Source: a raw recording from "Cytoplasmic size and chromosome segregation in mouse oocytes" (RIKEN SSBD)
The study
The authors artificially halve or double the cytoplasm of mouse oocytes, film them with controls through meiosis I, and test whether cytoplasmic size matters for the spindle, which has no centrosomes, and for chromosome segregation.

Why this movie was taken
It is one raw recording of many, collected to compare oocytes of different cytoplasmic size. Whether this oocyte was halved, doubled or a control was not recorded; the meaning of "L5" in the file name is not explained. Left panel: confocal fluorescence, a maximum projection of 11 planes 4 µm apart, so depth is lost. No markers are named: green (EGFP) is probably spindle microtubules and magenta (mCherry) probably chromosomes, both inferred. Right panel: transmitted light, middle plane only. 0.119 µm per pixel, field 53 µm, so the whole cell may not fit. 200 frames, about 5.03 min apart, 0 to 1000 min; the stage at time 0 is not recorded. 21 frames are missing and black. Whole-field jumps are probably the microscope re-centring. Images are smoothed, gamma 0.8, with one fixed contrast per channel; bleaching is uncorrected. The recording was not chosen for what it shows and may be uneventful.

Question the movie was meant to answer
How do the spindle and chromosomes behave over time in meiosis I, and does this differ with cytoplasmic size?

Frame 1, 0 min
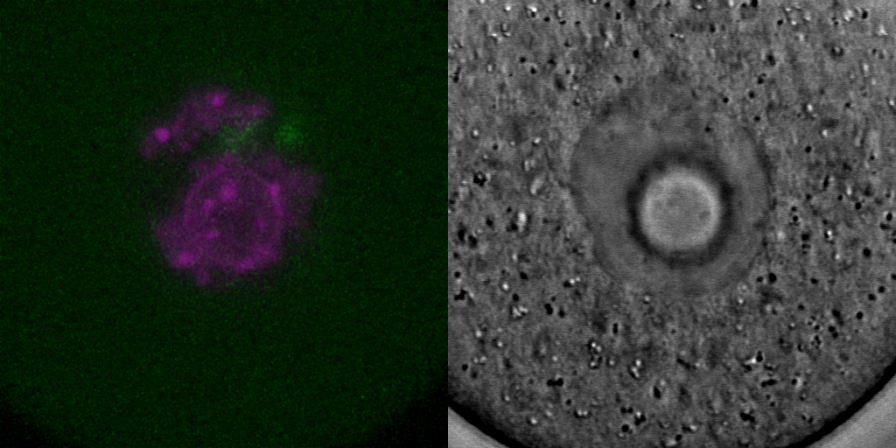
This mouse oocyte is still arrested in prophase of meiosis I. Its nucleus, the germinal vesicle, remains intact: in transmitted light a smooth compartment about 23 µm across excludes the granular cytoplasm and holds one large, round nucleolus. The probable chromosome marker shows chromatin forming a ring around the nucleolus, with more spread through the nucleoplasm and several bright spots, probably clustered pericentromeric heterochromatin. In other studies, such a ring marks fully grown oocytes able to resume meiosis.

Microtubules, if that is what the other marker labels, are not yet a spindle. Only a diffuse haze and two faint patches on one side of the nucleus stand out, perhaps acentriolar microtubule-organizing centres, though the projection hides their depth.

Normally, Cdk1 activation dissolves the nuclear envelope. Microtubules then grow around the chromosomes, and motors sort them into a bipolar spindle without centrosomes. Kinetochores align the paired homologues, the spindle moves to the cortex, and anaphase sends half the homologues into a small polar body.

The experiment asks whether cytoplasmic volume, which sets the supply of spindle components and dilutes signals released by chromosomes and nucleus, changes spindle assembly and segregation accuracy. The cell extends beyond the field, so its size class cannot be judged here.

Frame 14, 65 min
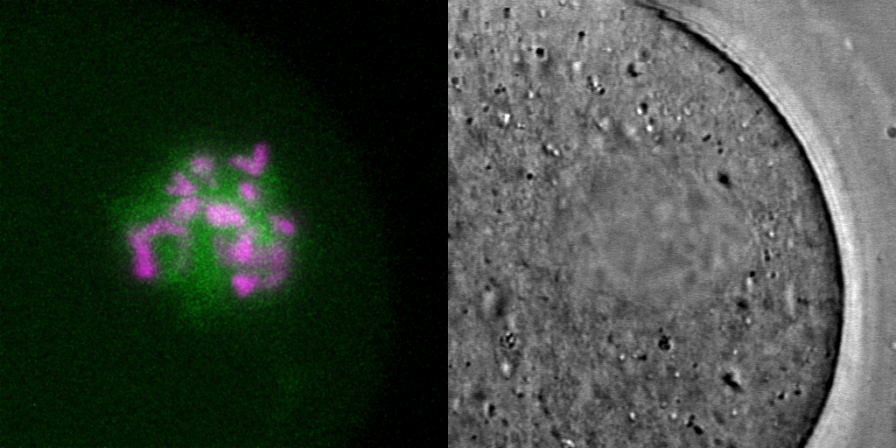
The oocyte has resumed meiosis: its germinal vesicle breaks down between 30 and 40 min. At 30 min the nucleus still holds its nucleolus, though its outline is less regular and the chromatin is gathering into coarser threads. By 40 min the boundary and nucleolus are gone and the chromatin forms bright, compact bodies. Cdk1 probably drives this by phosphorylating lamins, nuclear pore proteins and nucleolar components while condensin compacts the chromosomes.

The probable microtubule signal, weak at breakdown, spreads among and around the chromosomes by 55 min and brightens by 65 min. In other mouse oocytes, Ran-GTP made at chromatin and acentriolar organizing centres promote such growth; either could act here. Granules are again largely excluded from this zone at 65 min, now with no sharp nuclear boundary.

The chromosomes, presumably paired homologues, lie scattered across about 20 µm. No clear poles or plate are visible, so microtubule assembly has preceded bipolar sorting and alignment.

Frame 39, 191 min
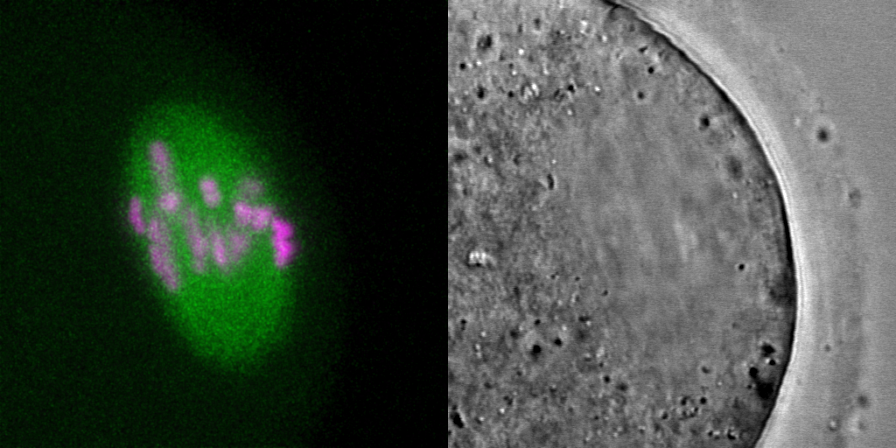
The oocyte builds a bipolar spindle while its chromosomes begin to congress. The probable microtubule signal intensifies and becomes a blunt oval by 106 min. It lengthens to about 30 µm by 131 min, with chromosomes still scattered and several at its margins. By 151 min it is about 34 µm long and both ends are largely chromosome-free. With no centrosomes, kinesin-5 probably slides antiparallel microtubules apart while other motors and organizing centres gather the poles.

By 191 min the chromosomes occupy a broad central band, many drawn into rods along the spindle axis. This suggests that homologues, still joined by chiasmata, are being pulled toward opposite poles. Staggered positions indicate prometaphase, not a settled metaphase plate; no separation is visible.

The spindle axis turns until it lies roughly along the nearby cortex. The spindle could be rotating inside the cell or the whole oocyte rolling, so its closer approach to the cortex is not yet proof of migration.

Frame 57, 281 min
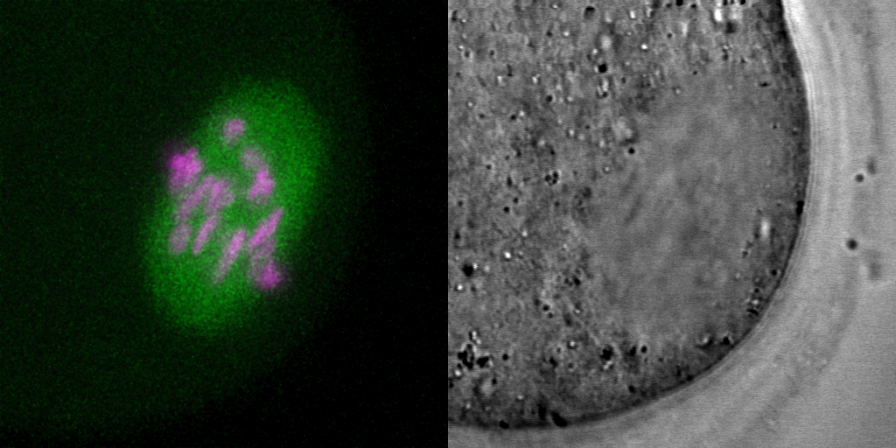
The oocyte holds its bipolar spindle steady while its chromosomes keep sorting, still in prometaphase about four hours after nuclear breakdown. The spindle stays a blunt barrel roughly 30-35 µm long, so its assembly and turnover are probably near balance.

Inside it, most bivalents are now slender rods parallel to the spindle axis, consistent with opposing pulls on joined homologues. Their positions keep changing: between 236 and 266 min an outlying rod appears to rejoin the central band, while another body remains poleward at 281 min. Bright chromosomes also persist at both spindle margins. No tight plate forms and no homologues separate. In other mouse oocytes, attachments are corrected for hours, and unstable ones help the spindle checkpoint restrain APC/C; that could explain this slow phase.

The spindle turns about 40° yet stays roughly parallel to the nearby cortex, which favours rolling of the whole oocyte over independent rotation. Cortical migration is still unproven.

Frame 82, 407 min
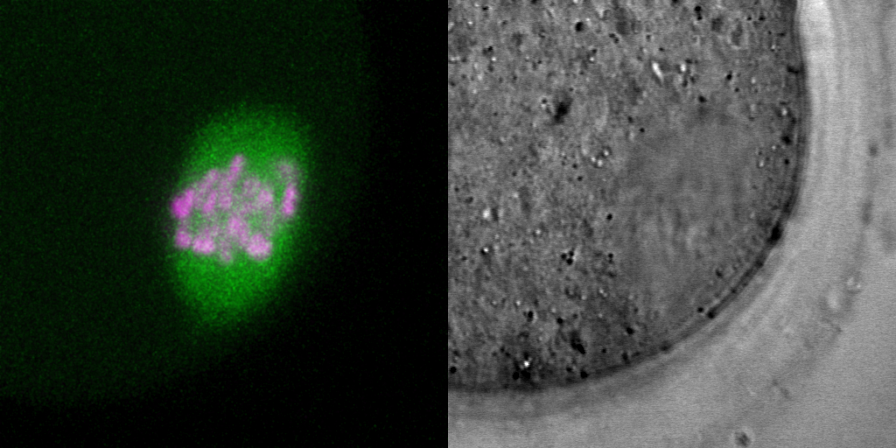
The oocyte gathers its bivalents into a metaphase plate about 5 to 6 hours after nuclear breakdown. Until 322 min they stay staggered. By 342 min most form a central band, but one axis-aligned rod sits apart at the cortex-facing margin and another body lies poleward. The poleward body is in the plate by 367 min, and no outlier remains by 387 min, when the plate is at its tightest, about 7 µm deep. Late outliers probably correct their attachments until opposing kinetochore pulls balance, helped by chromokinesins pushing on chromosome arms.

The chromosomes then spread along the spindle axis, to about 9 µm at 397 min and 12 µm at 407 min, with a row toward one pole and a looser set toward the other. This could be early anaphase I, with separase cleaving arm cohesin. However, the spindle also looks shorter, about 28 µm against 31 µm at 387 min, so a tilt in depth might simply expose the plate's face. Homologue separation therefore remains unproven.

The spindle stays roughly parallel to the cortex and edges closer to it, the projected gap narrowing from about 5.5 to 4 µm. This is a small, slow approach, which migration or rolling of the cell could produce.

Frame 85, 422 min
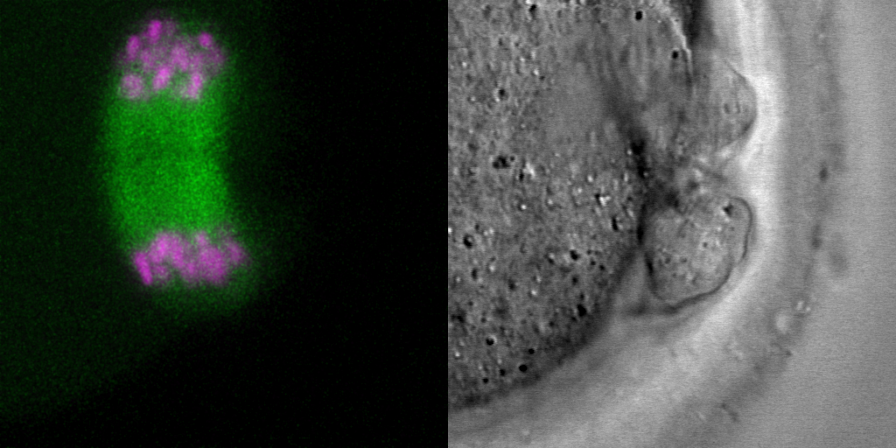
The oocyte is in anaphase I. Its homologues have separated into two sets about 16 µm apart by 417 min and 23 µm apart by 422 min, roughly 1.5 µm/min. This supports early anaphase at 407 min over a mere tilt. APC/C has presumably activated separase, cutting arm cohesin. No laggard is visible in the midzone, but chromosome numbers cannot be checked in this projection.

The probable microtubules shift from the poles to the midzone within five minutes, leaving chromosomes near the spindle ends. Kinetochore-fibre shortening probably drives this together with sliding in the new central spindle.

The cortex, smooth at 417 min, throws out two bulges by 422 min, with an indentation between them beside the midzone. The central spindle probably activates RhoA and actomyosin there, while Ran-GTP from each chromosome set may promote the bulges. Two form because the spindle lies alongside the cortex, so which set enters the polar body is not yet evident.

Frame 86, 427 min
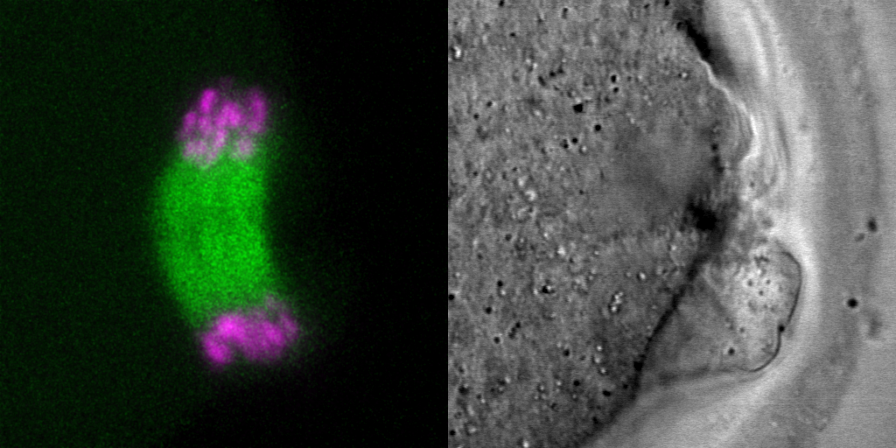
The oocyte is still in anaphase I, but its two cortical bulges now behave differently, breaking the symmetry of division. The bulge beside one chromosome set flattens by roughly half, while the other persists and its base broadens. The chromosome set there now overlaps the base of this bulge, so it is the likelier polar-body set. Overlap in a projection does not prove entry. Small differences in cortical tension may decide the outcome, since cytoplasm squeezed from one bulge by actomyosin could favour the other.

Homologue separation slows to about 0.4 µm/min, with the sets now roughly 25 µm apart. No laggard is visible in the midzone.

The probable microtubules brighten between the sets, consistent with central-spindle bundling, and the spindle bows with its concave side facing the cortical indentation. Furrow pressure against the midzone, or cortical attraction of both ends, could bend it. Cytokinesis is not complete, because microtubules still span the sets.

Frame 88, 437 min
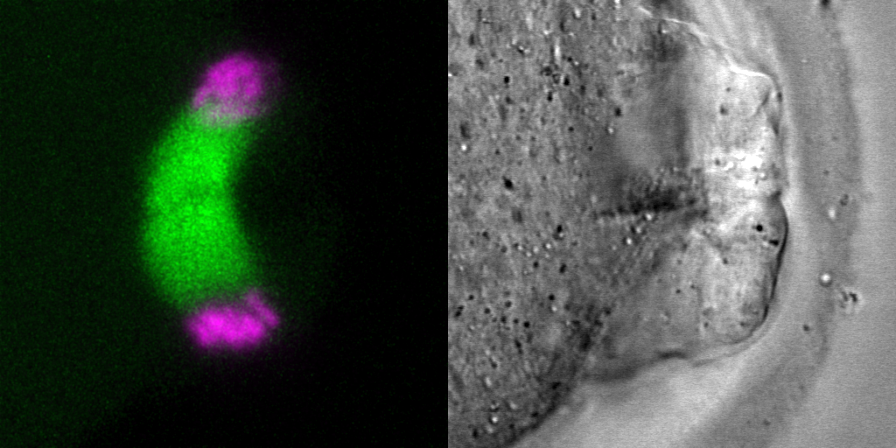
The oocyte is still in late anaphase I, and the side that will form the polar body is undecided again: the bulge that had flattened by 427 min refills by 432 min and matches its neighbour by 437 min. The two granule-poor bulges now abut as one broad protrusion with a notch between them. Each chromosome set overlaps the base of a bulge, so actomyosin pressure is probably shifting cytoplasm between them.

The sets move from about 25 to 28 µm apart, probably by central-spindle sliding. Each set packs closer, so individual chromosomes are harder to resolve.

The spindle bows deeper, from roughly 3 to 5 µm, its midzone displaced away from the notch. A dark granular line runs from the notch across the midzone, perhaps the advancing furrow or a membrane fold. That favours furrow pressure as the bending force, though cortical pull on both ends remains possible; in activated mouse eggs in meiosis II both forces act, an inward RhoA-driven furrow and an outward Cdc42-driven attraction of the chromosome sets (PMC8448345). Microtubules still span the midzone, so cytokinesis is incomplete.

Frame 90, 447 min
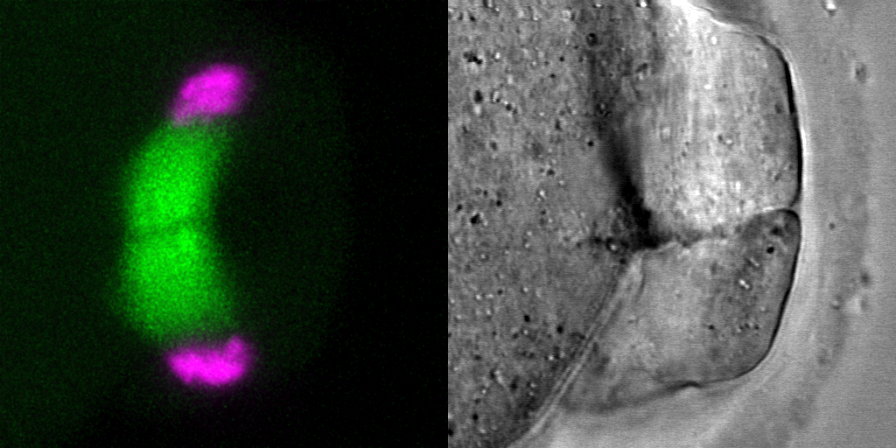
The oocyte is now dividing its cytoplasm, with one lobe starting to look like the polar body. The notch deepens into a line that runs inward to the spindle midzone by 447 min. From there a sharp double line, probably two apposed membranes, separates this lobe from the granular cytoplasm. One chromosome set overlaps the lobe. The other lobe is also set off from the granular cytoplasm, by a broad dark band along its inner side, but this band is diffuse and need not be a membrane; it could be the shadow of the oocyte's cortex above or below a lobe still joined to it. Because transmitted light shows one plane and the spindle is projected, the lobes' fates remain open, with the sharply bounded one likelier to be expelled.

The homologue sets separate steadily from about 28 to 32 µm, probably through sliding in the central spindle. A thin gap sharpens across the probable microtubules in line with the furrow. It could mark antiparallel overlaps whose dense crosslinkers exclude the marker, an early midbody feature, or local furrow compression. The spindle is only slightly narrowed there and still spans both sets, so cytokinesis is incomplete. Its bow stays about 5 µm.

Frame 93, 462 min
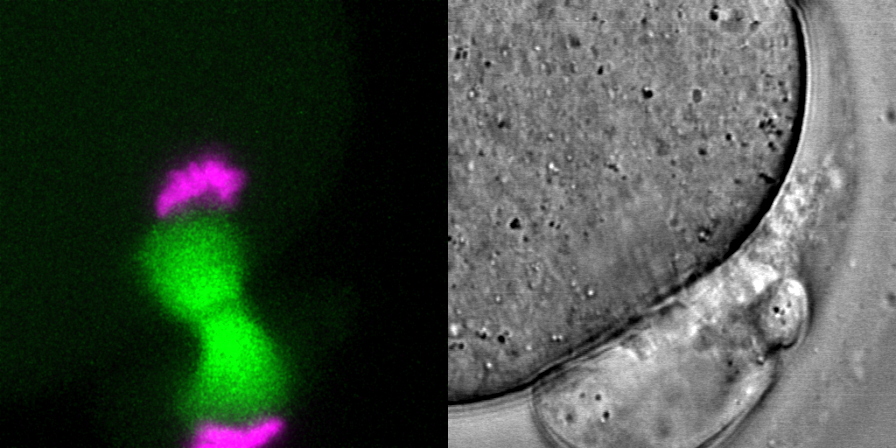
The oocyte settles which half it expels, and its spindle turns from lying along the cortex to crossing the new cell boundary steeply. At 452 min both lobes persist. The larger one then rounds back into the oocyte, giving a smooth, spherical contour by 462 min, while its neighbour stays outside as the polar body. Meanwhile the spindle swings by about 20° and loses its bow, so one chromosome set lies in the polar body and the other inside the oocyte. In activated mouse eggs in meiosis II, furrow contraction on one flank and cortical attraction of the chromosomes rotate the spindle in this way, and the losing protrusion collapses as actomyosin invades it (PMC8448345); the same forces probably act here. A small rounded body beside the polar body may be a bleb or fragment.

The spindle waist, still about 8 µm wide at 452 min, narrows to roughly 7 and then 6 µm by 462 min, in line with the new cell boundary. The probable microtubules brighten near the waist, especially on the polar-body side, and a thin dim gap persists there. This fits actomyosin compressing the central spindle into a midbody. Microtubules still bridge the cells, so abscission is not shown.

Homologue separation peaks near 34 µm at 452 min and then appears to stall or shorten, though the polar-body set is cut off by the field edge.

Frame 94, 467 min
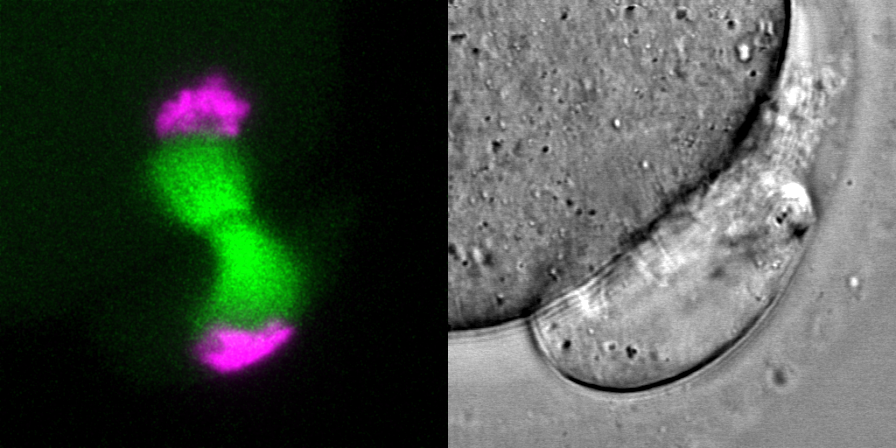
The oocyte and polar body stay joined by a compressed central spindle that the furrow keeps squeezing. The probable microtubules at the cell boundary narrow from about 6.2 to 5.7 µm in five minutes, a little slower than the roughly 0.2 µm/min before. The thin dim gap persists there, and the polar-body half is still brighter beside it. The contractile ring may now be working against a dense microtubule bundle maturing into a midbody. Abscission is not shown.

With the whole polar-body set in view after re-centring, the homologue sets lie about 28-29 µm apart, with no laggard visible between them. Separation has stopped and appears to have shortened from its peak, though tilt could explain that. Central-spindle sliding has probably ended. The expelled set is compact near the outer cortex, while the retained set lies well inside the oocyte, which fits a spindle that now crosses the boundary.

The polar body presses broadly against the oocyte. Its small neighbour is no longer a distinct sphere; it may have been reabsorbed or left the focal plane.

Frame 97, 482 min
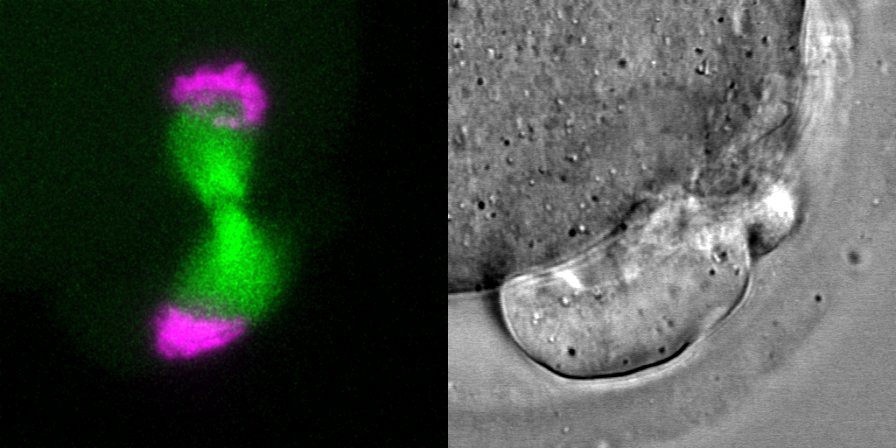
The oocyte's contractile ring goes on closing at a nearly constant pace. The probable microtubule bridge to the polar body narrows from about 5.7 to 3.3 µm in fifteen minutes, roughly 0.15 µm/min, and its two halves taper into an hourglass. Actomyosin is probably packing the remaining central-spindle microtubules into a midbody. The dim gap still marks the waist, but microtubules cross the boundary, so abscission is not shown.

The homologue sets stay about 27-29 µm apart, supporting an end to sliding. The whole spindle swings back by roughly 15-20°, perhaps because the polar body shifts against the oocyte. The retained chromosomes form an arch around their spindle end; this could be real rearrangement or a ring seen at a new tilt. They show no obvious decondensation.

The polar body shortens in the imaged plane, and a deepening cleft sets off a knob at one end. The small neighbour was therefore probably not reabsorbed; whether it is a bleb or separate fragment remains unclear.

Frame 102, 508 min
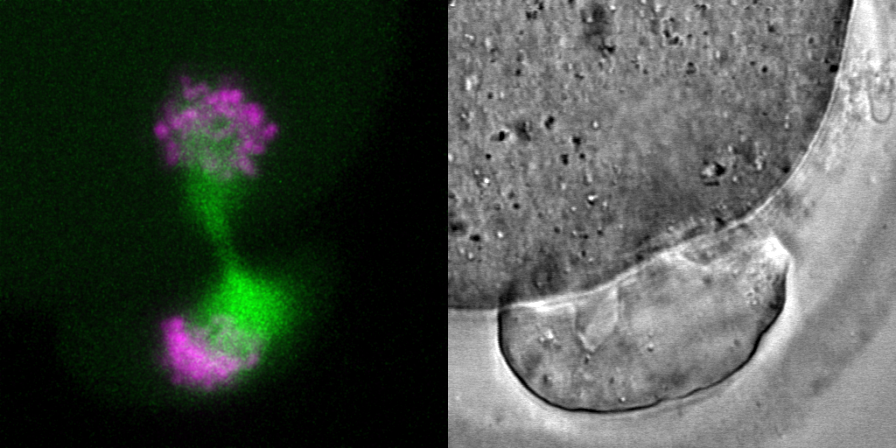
The oocyte has nearly closed its cytokinetic furrow and appears to be leaving anaphase I for meiosis II. The probable microtubule bridge narrows slowly from about 3.5 µm, keeping its dim gap through 497 min, then thins to under 2 µm by 508 min. It remains continuous, so abscission is not shown. The boundary with the polar body becomes a smooth line, and the knob is no longer distinct.

The retained chromosomes keep their arch until 497 min, then loosen by 508 min into a rosette about 14 µm wide, with many bodies individually resolved and microtubule signal among them. The oocyte's half-spindle dims and thins into a stalk, while the polar-body half stays bright. Rising Cdk1 activity probably lets central-spindle microtubules disassemble as new ones grow around condensed chromosomes; no nucleus reforms.

The expelled chromosomes also spread back over their spindle half, and the sets draw from about 30 to 27 µm apart. Change at both ends favours real rearrangement, though tilt may contribute. A bipolar meiosis II spindle is not yet visible.

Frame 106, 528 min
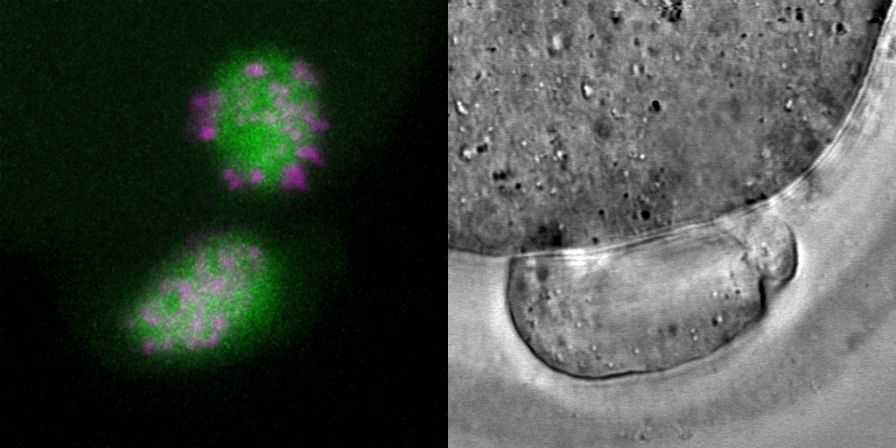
The oocyte dismantles its meiosis I spindle and starts assembling the next. By 513 min the probable microtubule bridge is broken, its oocyte stalk tapering to a point short of the boundary; by 518 min the stalk is gone. This ends visible microtubule continuity, but membrane abscission remains unproven.

The retained chromosomes spread around a microtubule ball roughly 14-16 µm wide, many lying at its margin as separate, condensed bodies by 518-528 min. Chromosome-driven nucleation and outward forces, perhaps from chromokinesins, probably produce this arrangement. Mouse oocytes in meiosis I pass through a similar stage before bipolarity. No two poles or plate are visible yet.

The polar body also reorganizes: its bright half-spindle disperses into a haze while its chromosomes spread from one side through an oblong zone. It probably shares the oocyte's cytoplasmic state, with no clear nucleus reforming. A cleft and knob recur at its end, suggesting continued cortical contractility.

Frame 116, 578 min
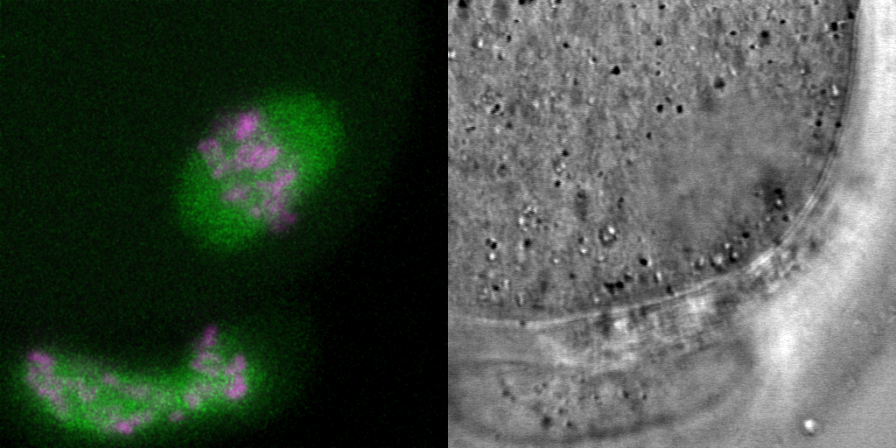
The oocyte builds its meiosis II spindle much faster than its first. The probable microtubule ball lengthens by 538 min and is about 25 µm long by 543 min, shorter than the 30-35 µm spindle of meiosis I. Chromosomes are still scattered then, with one beyond a pole until 553 min. Most form an oblique central band by 563 min; the last outlier nears its edge and is no longer separate by 568 min. By 578 min the band is about 8 µm deep, a loose plate rather than a settled metaphase. Microtubules and spindle proteins left from meiosis I probably speed assembly. The spindle lies roughly along the nearby cortex, as mouse meiosis II spindles usually do.

The polar body assembles no comparable spindle. Its chromosomes spread into two clusters, with a deep cortical cleft between them at 553 min, but the cleft regresses and the chromosomes spread along a continuous crescent by 578 min. Actomyosin squeezing probably redistributes them; this is not evidence of a second anaphase.

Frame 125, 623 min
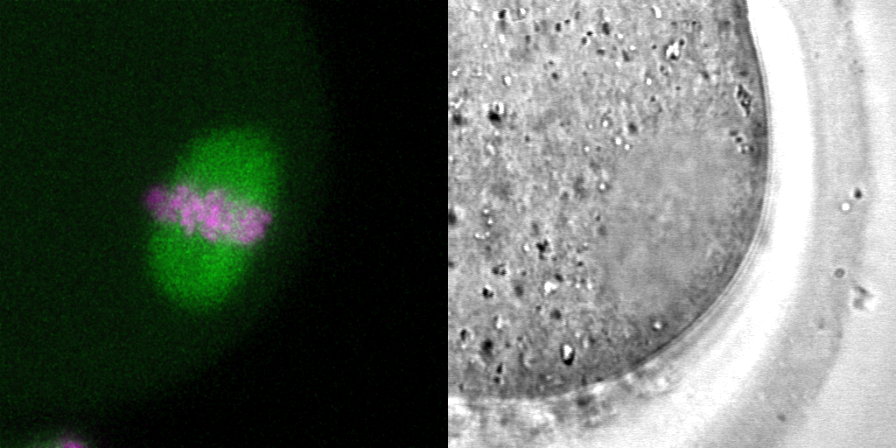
The oocyte brings its chromosomes onto the meiosis II spindle's equator, but not in one direction only. Although no outlier stood apart at 568-588 min, at 598 min one body lies near each spindle pole, up to 10-11 µm from the central band. By 603 min one is still far poleward and a second body or arm projects from the band into the opposite half. A poleward body remains at 608 min, and a rod lies just off the band at 613 min. In other mouse eggs, a few chromosomes travel almost to a pole during prometaphase II before they are bi-oriented (PMC6680117), so these are probably chromosomes whose attachments were not yet balanced. The two bodies at 598 min carry nearly equal marker signal, so a pair of sisters parted early is also possible; the projection cannot decide.

By 623 min every visible chromosome has joined a plate about 15 µm wide and 5 µm deep, consistent with metaphase II. No separation into two full sets is visible.

The spindle stays about 22-24 µm long and turns about 25-30° while remaining roughly along the nearby cortex, again favouring rolling of the whole oocyte. Mouse eggs normally arrest here because Emi2 inhibits APC/C; one aligned frame cannot show arrest.

The polar body's chromosomes remain condensed and scattered, and its surface folds by 603 min, before it largely leaves view.

